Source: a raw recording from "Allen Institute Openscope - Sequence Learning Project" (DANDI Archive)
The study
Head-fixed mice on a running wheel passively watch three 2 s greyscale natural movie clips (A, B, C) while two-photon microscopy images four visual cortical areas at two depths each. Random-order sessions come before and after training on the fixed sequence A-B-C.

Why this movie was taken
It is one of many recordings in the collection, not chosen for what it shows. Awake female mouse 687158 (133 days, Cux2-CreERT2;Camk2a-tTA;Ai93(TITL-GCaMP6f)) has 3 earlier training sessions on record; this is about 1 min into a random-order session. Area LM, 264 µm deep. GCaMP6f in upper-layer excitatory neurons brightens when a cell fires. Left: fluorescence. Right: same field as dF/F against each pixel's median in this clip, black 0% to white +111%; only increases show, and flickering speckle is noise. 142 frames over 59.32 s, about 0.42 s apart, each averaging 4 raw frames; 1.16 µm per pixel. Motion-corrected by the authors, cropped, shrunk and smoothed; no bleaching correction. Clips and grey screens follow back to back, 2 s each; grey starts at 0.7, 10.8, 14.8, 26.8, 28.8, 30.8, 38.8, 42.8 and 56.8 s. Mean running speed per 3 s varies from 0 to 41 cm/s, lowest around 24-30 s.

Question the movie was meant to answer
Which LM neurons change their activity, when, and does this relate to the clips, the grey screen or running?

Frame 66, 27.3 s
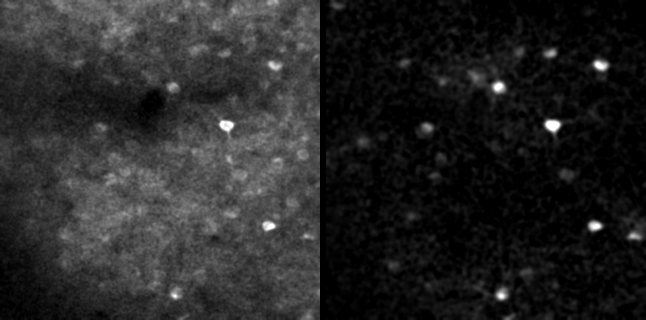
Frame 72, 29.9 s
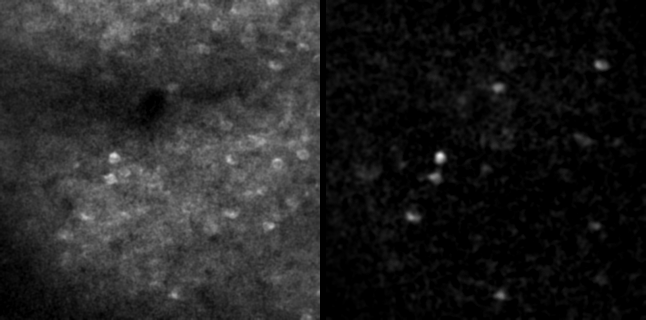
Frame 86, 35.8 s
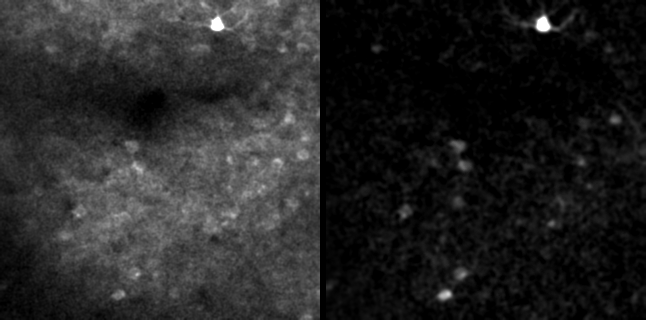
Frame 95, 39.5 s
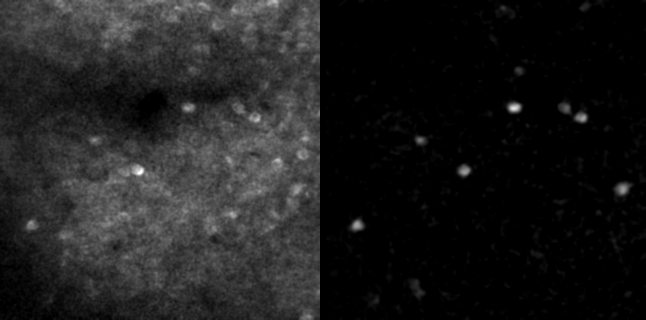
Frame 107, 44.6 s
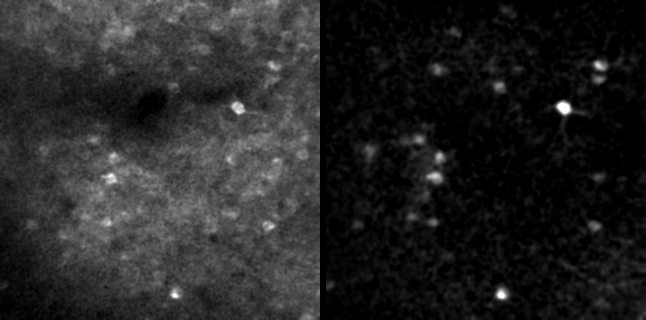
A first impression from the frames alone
An ensemble of about seven scattered LM neurons from the long grey run reappears about 15 s later, together in one late-grey frame. Seen: somata active at 27.3-30.3 s (upper right, upper vessel margin, two touching cells below the vessel, one lower left, one lower edge, one lower right) match by position seven somata lit together at 44.6 s. The notes linked only three of these. Both episodes are in grey. The cell below the vessel, the lower-edge cell and the lower-right cell are also active at some point in 0.0-3.8 s, and the upper-right cell at 3.8 s. The 44.6 s frame also contains other cells, and two other grey stretches (from 10.8 and 14.8 s) lack the group. Inference: a recurrently coupled assembly or an internal-state motif that can return without a clip. The main rival is a small shift in depth that brings the same somata into the plane, although lit dendrites on the lower-right cell at 26.5 s argue that this member really fired.

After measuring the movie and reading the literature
Seven visual cortex cells flash together twice
In one minute of recording, the same seven of 112 tracked nerve cells in a mouse visual area were active together twice, about 16 seconds apart and more than independent firing would usually give, but two occurrences cannot say whether a wired group, a passing body state or something else caused it.

What is untested comes first: two episodes in a one-minute excerpt cannot reveal a cause. Recurrence over the hour, pupil, video, unbinned speed and measured depth were not available, and the link with running was not significant.

What is seen is solid. Seven excitatory cells scattered across a 370 um field of area LM were active together around 27-30 s and again at 44.6 s. All seven reach z 8 or more at frame 107, all seven are on at frames 67-68, and outside the two episodes no frame has more than three. Two are active at no other time; five also fire on their own.

Some wording needs changing. Episode 1 starts with four cells at 26.5 s, at the end of clip B, and is staggered. Episode 2 is brief; its peak frame straddles grey and B, though two members rise one frame earlier. Five other grey stretches lack the group, so grey alone is not the trigger. Frames average 0.42 s, so finer synchrony is unknown.

A focus change is unlikely but not excluded. Seventy-three inactive somata barely change at frame 107 (mean 0.011), and a depth proxy that tracks running differs in sign between most of episode 1 and frame 107. Against that, faint background texture at 107 resembles frames 66-69 more than chance, and small changes in the inactive somata correlate 0.34 between episodes. Residual neuropil activity could do this too.

Chance is also unlikely but open. Of eight cells sustained in episode 1, six are among the 15 of 112 active at frame 107, a match never reached by shifted or rate-weighted draws. A blind scan picks the same pair, p 0.005 to 0.05 by threshold, but the scan reached 0.05 in three of six movies, elsewhere with only two or three cells. Two cruder scans found nothing here.

I favour, as inference, a shared state or movement signal (about 50%). Episode 1 falls while the mouse is still and episode 2 in a slower bin, but rho with speed is -0.45, p 0.15. In two earlier same-field movies the mouse was almost motionless and at most two of the seven were active at once, so stillness alone does not recruit them. A wired assembly (about 20%) cannot be separated.

Nothing on this is in the dataset record, and no project paper was found. Recurring ensembles in awake visual cortex, many transient, are established (PMC8376248), as are running-suppressed cells in a survey that includes LM (PMC8967903) and coordinated fidget responses (PMC9512619). What is left is one small further instance of a known kind.

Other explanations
Recurrently coupled assembly (about 20%). For: repeats with 7 of 7 members; residual correlation outside both episodes. Against: only 2 episodes, of different time course; 5 of 7 fire separately; 0 of 2 same-field movies. Coupling cannot be separated from common input here.

Chance among many cells and frames (about 15%). For: cosine p 0.75, overlap p 0.18; blind scan only 0.005-0.05, and p<=0.05 in 3 of 6 movies. Against: targeted tests p 5e-5 or below.

Depth shift or motion (about 7%). For: resting texture at frame 107 correlates with frames 66-69 at 0.07-0.12, above the 95th percentile of 0.041; the pattern of small changes across 73 inactive somata correlates 0.34 between episodes against a 95th percentile of 0.22; texture components track cell count (r -0.54, 0.46) and PC0 tracks speed (0.67). Leftover neuropil activity would do the same. Against: in-plane shift within 0.25 px; the inactive somata change by 0.011 (sd 0.034) at 107 against 0.32-1.07 in the seven; most texture-matched frames to 107 have 0-2 cells on. A depth proxy from the 251 um movie tracks running (rho 0.65) and differs in sign between most of episode 1 and frame 107; its relation to cell count is -0.16, p 0.057. Lit dendrites on 1 of 7 cells at frame 64.

Visual drive by clip history (about 5%). For: a B clip precedes both episodes, directly or one grey earlier. Against: B-to-grey at 14.8 s gives 0 cells, and 2 members rise before B onset at 44.8 s.

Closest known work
Nearest: PMC8376248, Long-term stability of cortical ensembles (opened passages). Same: coactive layer 2/3 ensembles recurring in spontaneous and evoked activity of awake, free-to-run mice, judged against circular shifts; about half of spontaneous ensembles transient; cells with negative locomotion correlation and cells tuned to interstimulus periods shown. Differs: visual cortex with blue screen and gratings, longer sessions. Left as new here: only one further instance, in LM during grey between natural clips.

PMC9512619, fidget events (opened). Same: transgenic line and VISl included; up to 47% of excitatory cells co-active with small spontaneous movements. Differs: fidgets scored on video; no recurring seven-cell set in the passages read.

PMC8967903, running and higher visual areas including LM (opened). Same: diverse running tuning, including cells suppressed by running. Differs: single-cell tuning.

PMC11015011, onsemble/offsemble (opened). Same: repeated coactive groups, interstimulus cells. Differs: grating-locked.

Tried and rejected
All-pairs cosine similarity: p 0.75. Maximum frame-pair overlap: main p 0.18; it was significant in two other-mouse movies, rec_16015600 (13 cells, p 0.003) and rec_16014782 (3 cells, p 0.007), which did not survive the epoch scan (p 0.30 and 1.0) and were not pursued. Speed as sole cause: not significant. First epoch-scan script gave no output; rerun in checks. Depth proxy from the 257 um movie did not track running (rho -0.18), so it is not a working control. Regression on texture components explained 17-48% of variance but underpredicted frame 107 in 7 of 7 cells; components contain neuropil signal, so this is weak.
Could processing have made it? Each frame averages 4 raw frames (0.42 s), so onset order and true synchrony below that are invisible, and a mixed grey/B frame is unavoidable at 107. It is a single plane, not a projection. The clip-median baseline cannot create a transient in the left panel, where the cells are also seen. Smoothing cannot join cells 24 um or more apart. The 1-min excerpt does limit the count to two episodes.

